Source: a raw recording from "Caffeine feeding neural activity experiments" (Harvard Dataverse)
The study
Five starved, tethered female Drosophila were imaged in repeated 4-min trials before, during and after drinking sucrose alone (one fly), or sucrose with 8 mg/ml (one fly) or 40 mg/ml caffeine (three flies), to follow neural activity around feeding. Controls are the pre-feeding trials and the sucrose-only fly; trials of one fly are repeated measures.

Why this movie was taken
It is one post-feeding trial of high-caffeine fly 1 on an air-supported ball, starting 31.6 min after the start of its feeding trial (40 mg/ml caffeine + 8 mg/ml sucrose). All neurons express GCaMP6f and tdTomato. Top left: two-photon cross-section of the cervical connective, green GCaMP6f (calcium), magenta tdTomato (anatomy), dorsal up (inferred), not motion-corrected. The record places the paired giant fibres at the dorsal midline. Top right: motion-corrected GCaMP dF/F, black 0 or less, blue 40%, red 100%, orange 200%, yellow 300%, white 400% or more; F0 is from this trial's dim frames, and residual motion can mimic signal, mainly at edges. Bottom: synchronised side camera, head right. 243 frames, 0.986 s each (0-239.5 s), each averaging 16 scans; camera frames are averaged too, so steps are not resolved. 0.48 µm/px across.

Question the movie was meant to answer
Does activity in the connective change during this trial, where and when, and how does it relate to the fly's behaviour?

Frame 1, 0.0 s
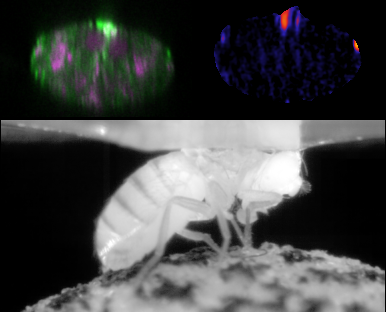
The cervical connective is the fly's neck cable: axons of descending neurons carry brain commands to the leg and wing circuits of the ventral nerve cord, while ascending axons report body state and movement back to the brain. Calcium enters axons when they fire, so GCaMP6f gives a slow readout of their activity, against tdTomato as a calcium-insensitive marker of anatomy. The two large, rounded tdTomato profiles with little GCaMP signal flanking the dorsal midline are probably the giant fibres, which drive escape. The trial asks whether swallowed caffeine alters this traffic. Caffeine is best known as an adenosine-receptor and phosphodiesterase blocker, but in flies its wake-promoting effect does not need the one known adenosine receptor and requires dopamine (PMC4751479).

Half an hour after feeding began, most of the connective is near baseline, with only faint speckle in dF/F. Axons at the dorsal midline are the exception, at roughly 100% or more and bright in raw GCaMP. A lateral patch is equally high, but it lies on the edge, where residual motion could produce it. The fly is standing quietly: its legs and the ball texture stay sharp through the averaged second, and its abdomen looks full, consistent with a meal. One frame cannot link the dorsal signal to caffeine or posture.

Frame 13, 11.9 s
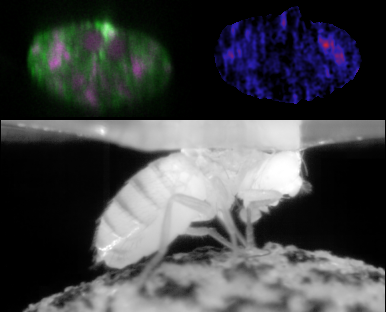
Activity spreads through the connective about two seconds after the fly has replanted its legs, so this burst does not simply accompany the step. At 7.9-9.9 s a middle leg and the leg beneath the abdomen blur and settle in new positions, yet the dorsolateral tracts stay near baseline. These tracts begin to rise on both sides at 10.9 s and peak at 11.9 s, when the legs are almost still; most axons stay below 60%, with two small patches near 90% in one tract. The ball barely moves, so this is not walking. In other work many ascending neurons report walking or resting, but single leg movements explain little of their activity (PMC10076225), so a postural command or a state signal is more likely here than direct leg feedback. The connective shifts about 1 µm and smears in this second, but raw GCaMP in the tracts gains 40-50% while tdTomato hardly changes, so most of the rise is calcium.

The dorsal midline signal behaves differently: it fades by 4 s, returns by 8-10 s while the rest is quiet, then drops as the others rise. The lateral edge patch comes and goes with it, so the two may be one active group, although the smear at 11.9 s could deepen this dip.

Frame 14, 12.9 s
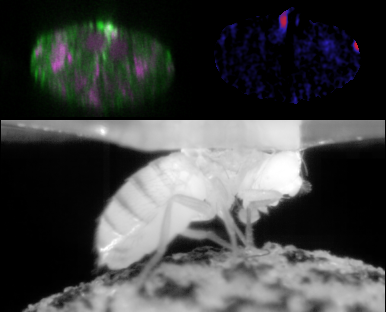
The widespread activity ends within about a second, and the leg beneath the abdomen shifts just as it ends. Most axons return to near-baseline speckle, including the dorsolateral tract that had peaked, where only a faint, diffuse rise remains. This suits a brief burst: GCaMP6f lets go of calcium at roughly 1-5 per second near room temperature (PMC5138832), so firing probably stopped soon after the peak. The leg blurs at 12.9 s, after the peak, so the burst may have included a descending command for that adjustment, but larger leg movements three to four seconds earlier had no such burst, and one case cannot show cause. The other legs and the ball hold still, so no walking follows. The connective has moved back by about 1 µm and sharpened, while tdTomato in the tracts stays nearly constant, so motion accounts for little of the fall.

The dorsal midline signal returns to about 90%, again together with the lateral edge patch and opposite to the rest. Raw GCaMP there was bright in both frames, so tissue smear may explain part of its dip, and firing in those axons remains plausible. The probable giant fibres stay dim, giving no sign of an escape command.

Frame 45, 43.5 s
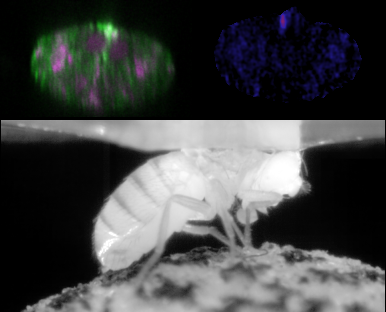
The fly repeatedly moves the leg beneath its abdomen, but the dorsolateral tracts respond only to the last of these movements. The leg moves at 29.7 and 33.6 s while these tracts stay silent, and again at 36.6-37.6 s; only then do axons on both sides rise, at 37.6-38.6 s, to about 55% in the side that still showed a faint rise at 12.9 s. They have largely faded by 39.6-40.6 s and stay weak to 43.5 s. Leg movement alone is therefore not enough, and these axons may instead carry a particular postural command or a change of state. The ball stays still, so the fly does not walk. As the abdomen draws in at 26.7-27.7 s, axons around the central midline rise weakly; held extension, at 22.8 and 43.5 s, has no such signal.

The dorsal midline axons go silent for several seconds around 19-26 s, then fire in a pulse above 100% at 33.6-34.6 s, when the lateral edge patch is also high and the rest of the connective is quiet. After another dip they return at 42.6-43.5 s, at roughly 70-110%. Intermittent firing of a separate axon group is the simplest reading.

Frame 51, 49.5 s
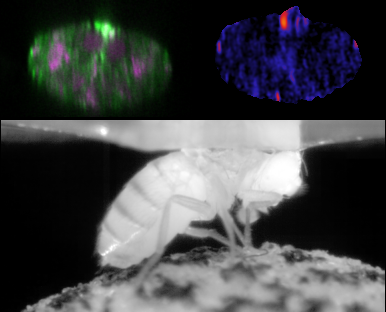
A small group of axons near the ventral midline switches on and stays on while the fly stands with its legs planted. These axons jump from near baseline to about 100% at 45.5 s and remain there through 49.5 s. The connective barely moves at first, so sustained firing is plausible, although they lie close to the edge. The dorsal midline axons dip, then strengthen well beyond 100% from 47.5 s while most other axons are still quiet, so the two sites do not simply follow general activity.

Broader activity comes last: dorsolateral tracts on both sides rise at 48.5 s, then a diffuse rise centres on the midline at 49.5 s. In that final second the abdomen draws forward and the antennal region blurs, so this traffic may carry abdominal or head commands or feedback; leg movement is not required. The connective also shifts then, and lateral edges brighten, so motion may inflate this last rise.

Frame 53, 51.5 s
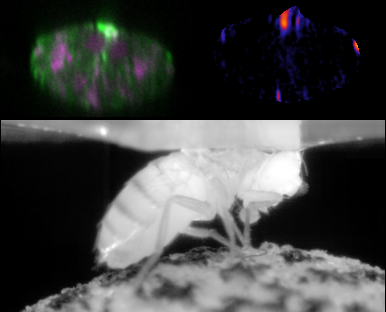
The broad activity switches off while two midline groups of axons keep their signal, so the connective now carries a few persistent channels against a quiet background. The diffuse rise thins at 50.5 s, lasting longest around the central midline, and is almost gone by 51.5 s. This stepwise decline over about 2 s fits the end of a brief bout of firing followed by calcium clearance. The tissue also shifts and its fine axonal streaks blur by 51.5 s, which could exaggerate the loss.

The dorsal midline axons stay well above 100%, and the ventral midline group remains near 100%, now about 6 s after it switched on. Their persistence favours sustained firing, perhaps tonic state or postural signals, over a short movement command. The legs and ball stay still, while the abdomen extends slightly backward again, so abdominal control or feedback is one possible role. The lateral patch that rises with the dorsal midline axons also stays high as the opposite edge fades. Raw GCaMP changes at that patch too, so it may belong to the same active group, with residual motion a weaker alternative.

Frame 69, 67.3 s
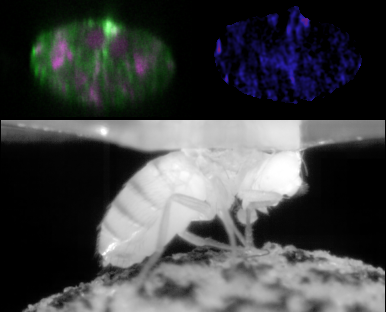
The two persistent midline channels shut off separately, and the fly then straightens a leg while the connective is almost silent. The dorsal midline signal is gone by 56.4 s, while the ventral midline axons are still near 80% and fade over about 3 s, reaching near baseline at 59.4 s, roughly 14 s after switching on. This staggered ending favours two independently controlled groups. The legs and abdomen change little as both fall, which weakens the abdominal-posture role I suggested. Raw GCaMP stays bright at the dorsal midline core through the silence, so brightness there partly reflects resting fluorescence or expression, not firing alone.

At 58.4-60.4 s the dorsolateral tracts rise faintly, mainly on one side, then fade until 64.3 s. At 65.3-66.3 s the leg beneath the abdomen blurs and straightens, with a slight jolt of the ball, and almost no axons respond. The connective starts to rise dorsally at the same time, by about 2 µm at 67.3 s, perhaps pushed by internal movement. Only then, 1-2 s after the leg, do axons around the central midline rise modestly as the abdomen draws in slightly. Raw GCaMP there gains about a third while tdTomato gains only about 4%, so most of this rise is probably calcium despite the displacement. The fly is not walking.

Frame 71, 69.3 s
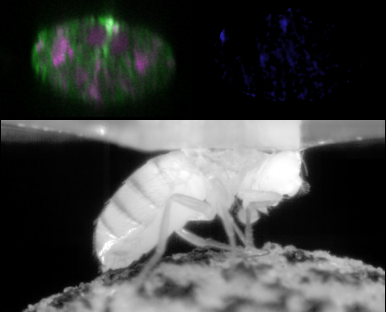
The broad rise proves to be a short pulse: it largely ends within a second, and by 69.3 s the connective is close to silent. Most axons have already dimmed at 68.3 s, with only weak signal left around the centre, which suits firing that stopped quickly followed by calcium clearance.

The abdomen blurs slightly at 68.3 s and extends backward by 69.3 s, while the legs and ball stay still. Together with the similar sequence at 49.5-51.5 s, this hints that central midline axons are active as the abdomen draws in and quiet as it extends. Abdominal motor commands or stretch feedback are therefore plausible again. The connective itself keeps rising dorsally, by a further 1.4 µm in these 2 s. This large, steady displacement continues while the signals fall, so position alone does not set the broad activity.

The dorsal midline axons peak at about 85% at 68.3 s, as the rest fade, then fall to a weak signal. This brief pulse differs from their earlier sustained activity, and both lateral edges light up alongside it, so they may be part of one group, though motion is harder to exclude during the displacement. The ventral midline group stays off.

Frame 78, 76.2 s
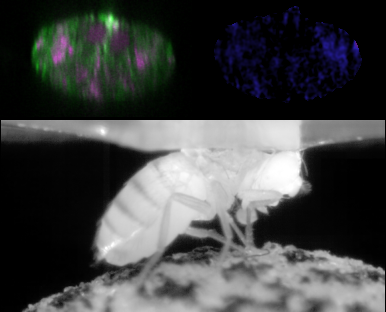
The fly shifts to a new stance, and different axon groups are active before and after. At 71.3 s the dorsolateral tracts on both sides rise weakly, before any clear posture change. The connective completes its slow dorsal displacement at about this time, nearly 5 µm in 7 s, and stays there with the same tdTomato pattern, so the same axons remain in view. By 73.2-74.2 s the abdominal tip has lifted and then extends backward, and the leg beneath it is higher. The early rise may therefore include descending postural commands, though the movement's onset is not resolved. Most axons are quiet at 74.2-75.2 s while the tip is held extended.

The dorsal midline axons exceed 100% at 73.2-74.2 s, then fade. A lateral edge patch rises and falls alongside them, after the tissue has stopped moving, which makes a shared displacement less likely and a shared input more likely.

A middle leg replants by 75.2 s. The abdomen begins to draw in at 76.2 s as one dorsolateral tract strengthens, still well below 100%. This suits postural control weighted to one side, or feedback from the abdomen or legs. The ball stays still, so the fly is not walking.

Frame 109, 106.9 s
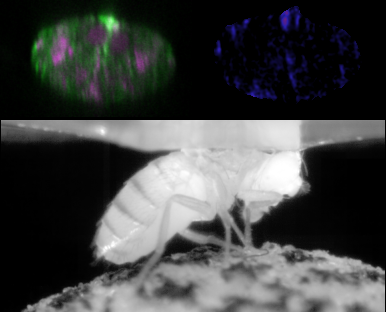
The dorsal midline axons and dorsolateral tracts keep switching on and off independently, and the strongest dorsolateral pulse comes as the fly flicks a leg. The connective is almost silent at 81.2 s. By 86.1 s the dorsal midline axons exceed 100% together with a weak, broad rise, strongest in one dorsolateral tract. At 88.1 s both dorsolateral tracts rise sharply, with spots near 60%, exactly as the leg beneath the abdomen blurs and lifts, and the dorsal midline axons are off. The leg is back down a second later and the tracts fall to less than half, so this pulse could carry the leg command, its feedback or both. At 91.0 s both dorsolateral sides are active again with the dorsal midline off; at 97.0 s the dorsal midline is active almost alone. These combinations suit separate channels, perhaps internal state versus posture, rather than one general arousal signal.

The dorsal signal now looks more like real calcium. Raw GCaMP brightens there at 106.9 s compared with 76.2 s while the tdTomato profiles barely move, and the strongest pulse, at 103.9-105.9 s, comes with almost no activity elsewhere. Small out-of-plane motion remains possible.

At 106.9 s a middle leg and an appendage beneath the head have new positions, and a thin central midline strand rises weakly, perhaps carrying related commands or feedback. The ball stays still, and the probable giant fibres stay dim.

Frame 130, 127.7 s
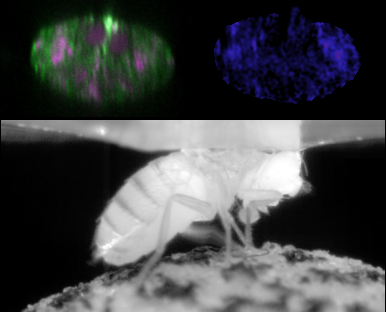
The dorsolateral tracts fire in two separate pulses, each with a leg movement, while the dorsal midline axons are off. After near-silence at 120.7 s, a middle leg is repositioned at 121.7-123.7 s, with a slight jolt of the ball, and both tracts rise as it replants, peaking at 123.7 s. They fade through 124.7 s and are almost silent at 126.7 s. At 127.7 s the leg beneath the abdomen blurs and lifts, and the tracts rise again, to about 55% on one side, with a weaker rise across much of the connective. The first pulse is thus over before the second movement and cannot be its preparation. Either pulse could carry command, feedback or both. The fly is not walking. The same leg also moves strongly at 116.8 s with almost no dorsolateral response, so the link is not fixed.

The dorsal midline had its own pulse: nearly off at 110.8 s, well above 100% from 113.8 to 117.8 s, then gone by 120.7 s. Raw GCaMP widens to one side during the pulse, while the neighbouring core stays bright throughout and the tdTomato profiles barely move. The switching axons therefore probably lie beside that constantly bright core. A lateral edge patch flares at 113.8 s and may be part of the same group.

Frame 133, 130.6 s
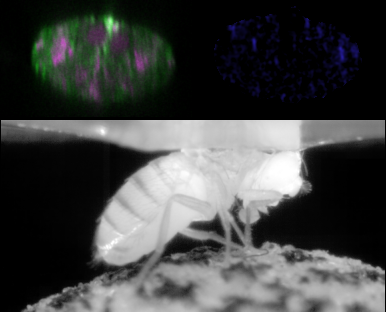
The connective falls silent over about 3 s as the leg beneath the abdomen comes to rest, and the dorsolateral tracts quiet last. The weak, widespread rise has mostly gone by 128.7 s, when that leg is already sharp in a lower posture. One dorsolateral tract keeps a weak signal through 129.6 s, and only thin strands remain on either side at 130.6 s. Calcium clearing from the most strongly active axons could explain this tail, as could a little continued firing, perhaps leg feedback while the stance settles.

The leg then holds its new posture while activity drops, so most of this traffic probably reports or commands movement rather than held position. The connective barely shifts throughout, making motion a weaker explanation for this fall than for earlier ones. The dorsal midline axons stay off while the neighbouring core remains bright in raw GCaMP, supporting resting fluorescence there. The ball stays still, and the probable giant fibres stay dim.

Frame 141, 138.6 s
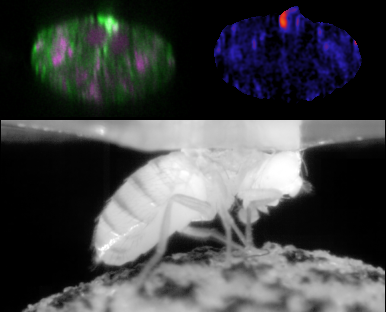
The dorsal midline axons fire, probably in two pulses, while the fly stands still, and the dorsolateral tracts join only at moments. The midline axons switch on near 100% by 131.6 s with the rest almost silent, weaken to a faint signal at 134.6 s, then return well above 100% from 135.6 s through 138.6 s. Raw GCaMP again widens to one side of the constantly bright core when they are on and narrows at 134.6 s, while the tdTomato profiles barely move, so real calcium changes are likely. The lateral edge patch largely tracks both pulses. Its raw GCaMP follows the same course, so these lateral axons probably share an input with the midline group.

A weak, broad rise at 135.6 s comes without a clear leg movement and is gone by 137.6 s, while the midline signal persists, again separating the two channels. At 138.6 s dorsolateral axons on both sides rise again, with spots near 55%, as the leg beneath the abdomen blurs slightly. Leg commands or feedback are plausible for this second rise, but not clearly for the first. The ball stays still.

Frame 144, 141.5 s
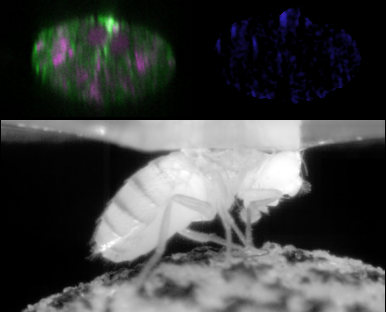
The connective's two channels shut down in sequence: the broad activity stops first and the dorsal midline axons about 2 s later. Most axons, including both dorsolateral tracts, drop by 139.5 s, which suits a brief burst of firing followed by calcium clearance. One thin dorsolateral strand keeps a weak signal to 141.5 s, so a few axons there may still be firing. The leg beneath the abdomen, slightly blurred at 138.6 s, sharpens as the burst ends.

The dorsal midline axons stay well above 100% at 139.5 s, weaken at 140.5 s and are only faint by 141.5 s, ending a pulse of about 5-6 s. The lateral edge patch fades along the same course while the tdTomato profiles barely move, which favours firing in a linked group of axons over a shared shift of the tissue.

The abdominal tip lifts slightly by 141.5 s without broad recruitment, so a small abdominal adjustment does not need this traffic. The ball stays still.

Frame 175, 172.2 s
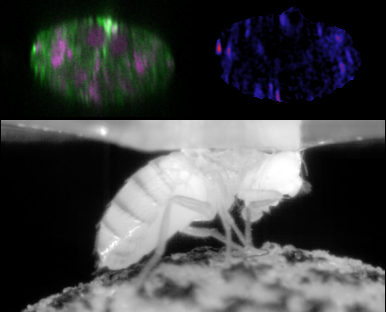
The ventral midline axons switch on again after about 105 s with only a brief flicker, so this channel probably works in occasional, sustained bouts. They are off at 163.3 s, appear at 164.3 s, exceed 100% at 165.3 s and remain active, though perhaps weaker, at 172.2 s. As they start, the dorsal midline axons and both dorsolateral tracts give a brief pulse at 163.3-164.3 s; the leg beneath the abdomen moves at 165.3-167.3 s and the abdomen draws strongly in by 167.3 s. The abdomen has partly extended again by 172.2 s with the ventral signal still on, so that signal does not simply follow abdominal posture.

Before this, the dorsolateral tracts rise weakly on both sides at 146.5-151.4 s and fall almost silent by 156.4 s. At 170.2-172.2 s small lateral groups on both sides reach about 70%, with one patch on the lateral edge near 105% that is also bright in raw GCaMP. The legs are nearly still then, so these groups need not report leg movement.

The dorsal midline axons fire in several short pulses, above 100% at 145.5, 149.4 and 163.3-164.3 s and weaker at 171.2 s, separated by silence, while their neighbouring core remains bright. The ball stays still.

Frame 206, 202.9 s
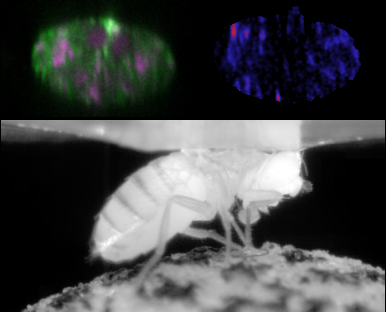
The ventral midline axons complete one sustained bout and begin another, while the fly mostly stands. They stay near 90-100% until about 182 s, then decline over a few seconds and are nearly off by 187-188 s, roughly 20 s after this bout began. They switch on again within a second at 194.0 s and are still on at 202.9 s. At 182.1 s they remain on while most other axons are quiet, which again favours an independently controlled channel, although its edge position leaves motion possible.

The dorsal midline axons fire repeatedly from 173 to 181 s, reaching about 200% at 175.2 s, then stay silent from about 184 to 197 s and return only in brief pulses at 197.9-200.9 s. A lateral edge patch accompanies them.

The dorsolateral tracts are unusually busy. They rise at 173-177 s, at 191.0-192.0 s to about 60% while the legs are almost still and an appendage beneath the head moves slightly, and again from 200.9 to 202.9 s, when one tract has spots near 95% and the abdomen lifts and extends backward. By contrast, at 182.1-184.1 s the leg beneath the abdomen blurs without recruiting them, so leg movement alone does not produce broad activity. Head, proboscis or abdominal signals, or a change of state, fit better here, though blur at 202.9 s could inflate that rise.

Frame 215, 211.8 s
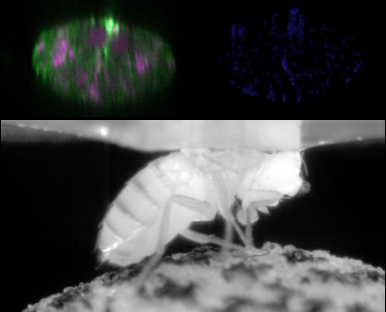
The connective's channels switch off one after another after a last broad pulse, as the fly moves leg and abdomen together. The ventral midline axons go first, weakening at 203.9 s and off by 206.8 s, so this bout of about 12 s was shorter than the one before. The dorsolateral tracts rise again at 204.9 s with the legs still. The dorsal midline axons pulse above 100% at 203.9 s, dip, then approach 200% at 207.8 s when most other axons are quiet, and are weak by 209.8 s. Raw GCaMP again widens beside the bright core while tdTomato barely moves, favouring real calcium; the lateral patches flare with them.

At 208.8 s a broad pulse, with dorsolateral spots near 80%, coincides with the clearest body movement of this interval: a middle leg changes posture, the abdomen draws in abruptly and the ball jolts slightly. The pulse is mostly gone a second later. Motor commands, feedback or both are plausible. A thin central midline strand precedes this pulse, strengthens with it to about 60% and outlasts it, probably as a separate axon group, perhaps one tied to the abdomen. By 211.8 s the abdomen has drawn in further amid near-silence, so held retraction needs little broad activity. The fly does not walk.

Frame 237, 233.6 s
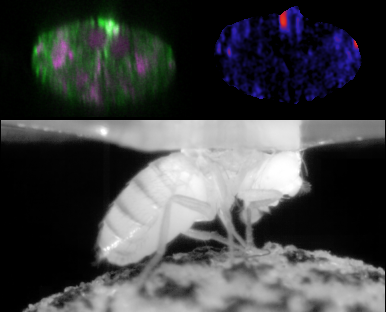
The two main channels alternate, then overlap. After near-silence at 215.7 s, the dorsal midline axons rise weakly by 218.7 s and well above 100% by 222.7 s while most other axons stay quiet, then are off by 226.6 s. A middle leg changes posture at 221.7-224.7 s and the abdomen draws in at 225.6-226.6 s, then extends again, with no dorsolateral response, so these movements do not require that traffic. The dorsal midline axons return above 80% at 231.6-233.6 s, and raw GCaMP again widens beside the bright core in both pulses while the tdTomato profiles barely move, which favours real calcium. Lateral patches flare both times, probably as part of the same active group. A thin central midline strand rises weakly only with the first pulse.

The dorsolateral tracts begin a weak rise at 229.6 s, clearest on one side, and spread on both sides by 233.6 s. Between those times the abdomen draws in once more and the rounded appendage beneath the head, perhaps the proboscis, changes position, while the legs hold nearly still. A descending command or head and abdominal feedback could explain the rise, but no leg movement does. The ventral midline axons remain off, the probable giant fibres stay dim, and the ball barely moves.

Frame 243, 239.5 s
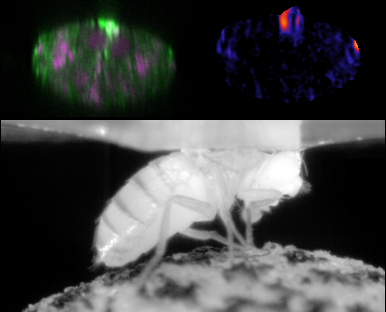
The dorsal midline axons outlast the broad activity and end the trial in a renewed pulse, while the rest of the connective nears baseline. The weak rise in the dorsolateral tracts fades by 235.5-237.5 s with the legs planted, which suits the end of a brief burst. The midline axons drop at 236.5 s, return above 100% at 237.5 s, dip and exceed it again at 239.5 s. Raw GCaMP narrows and widens with them beside the bright core, and the lateral patch follows closely in raw GCaMP too, favouring calcium in a linked set of axons. At 238.5-239.5 s the abdomen extends slightly backward and the rounded appendage beneath the head, perhaps the proboscis, looks partly drawn in, with little broad recruitment.

Over the trial, then, activity came as intermittent, partly independent channels in a fly that stood without walking. The dorsolateral tracts sometimes rose with a leg movement, but as often moved without one or stayed silent during one; the dorsal and ventral midline groups followed no visible behaviour consistently and perhaps report internal state. Attributing this to caffeine needs the pre-feeding and sucrose-only trials.

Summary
The connective carries descending brain commands and ascending feedback through the neck. In this trial the fly stood on an almost still ball, shifting legs and abdomen, while small axon groups switched on and off against a mostly quiet background. The dorsolateral tracts rose modestly, on both sides together (r = 0.92), for one to a few seconds (strongest at 11.9, 88.1, 127.7, 138.6, 173.2, 191.0, 200.9-204.9 and 208.8 s). Dorsal midline axons gave the largest recurrent signals, in pulses of seconds and often while other axons were silent, as at 33.6-34.6, 47.5-52.5, 103.9-105.9, 113.8-117.8, 135.6-139.5, 175.2-181.1 and 206.8-207.8 s. Ventral midline axons were active in three sustained bouts: 45.5 to about 58 s, 164.3 to about 186 s, and 194.0 to about 205 s. Broad activity usually ended within 1-3 s, consistent with brief firing and calcium clearance. The connective also moved dorsally by nearly 5 µm between 64 and 71 s and only slowly drifted back. The probable giant fibres stayed dim, with no sign of an escape command.

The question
The movie answers partly. Activity does change, in at least three places with separate time courses: the dorsolateral tracts, the dorsal midline and the ventral midline. The frames at 51.5 s (both midline groups on), 88.1 s (dorsolateral tracts with a leg lift) and 239.5 s (dorsal midline dominant) show this. The link to visible behaviour is weak. Broad rises coincide with leg movement at 88.1, 127.7 and 208.8 s, but equally clear leg movements at 8.9, 29.7, 65.3-66.3, 116.8 and 183.1 s drew little response, and dorsolateral peaks fell near leg movements no more often than chance (7 of 24 within 1 s). This fits work in which single leg movements explain little ascending activity while behavioural states explain more (PMC10076225). In an unfed fly of the same dataset that walked in bouts, activity across the connective followed the ball closely (r = 0.83), so the quiet here partly reflects a fly that does not walk. One-second averaging hides which comes first.

A caffeine effect cannot be judged from this trial. Dorsal midline signal exceeded 70% in about a third of frames here, against about 5% for the most active dorsal midline site in unfed trials of two other flies, but those flies differ and moved more. A second fly given the same dose showed large, slow waves across the whole connective that this fly did not. This fly's own pre-feeding trials and the sucrose-only fly are needed.

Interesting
First, the dorsal midline pulses rise and fall with patches at both lateral edges (r = 0.8-0.9). Displacement is an unlikely cause: beside the constantly bright core, raw GCaMP grows several-fold while tdTomato gains far less, roughly in proportion to GCaMP at all these sites, as channel bleed-through would, and the pulses do not follow the connective's measured position. They are therefore probably one set of axons with a shared input, perhaps state-related. Confidence is moderate to high for calcium and low for function. Volumetric imaging would exclude out-of-plane motion, and sparse labelling would identify the axons.

Second, the ventral midline axons switch on within a second or two and hold for about 11-22 s, even when most others are silent (182.1 s). They could carry a persistent internal signal. Confidence is moderate: raw GCaMP rises there with little tdTomato change, but they lie near an edge. Tracing them, and checking whether bouts recur in other trials and flies, would help.

Third, axons around the central midline tend to be active as the abdomen draws in or the head moves (49.5, 67.3, 208.8 s; modest correlation, r = 0.3-0.4), which could reflect abdominal commands or stretch feedback. Confidence is low, since these movements can also tug on the connective. Faster imaging with abdominal tracking and GCaMP restricted to descending or ascending neurons could separate command from feedback.

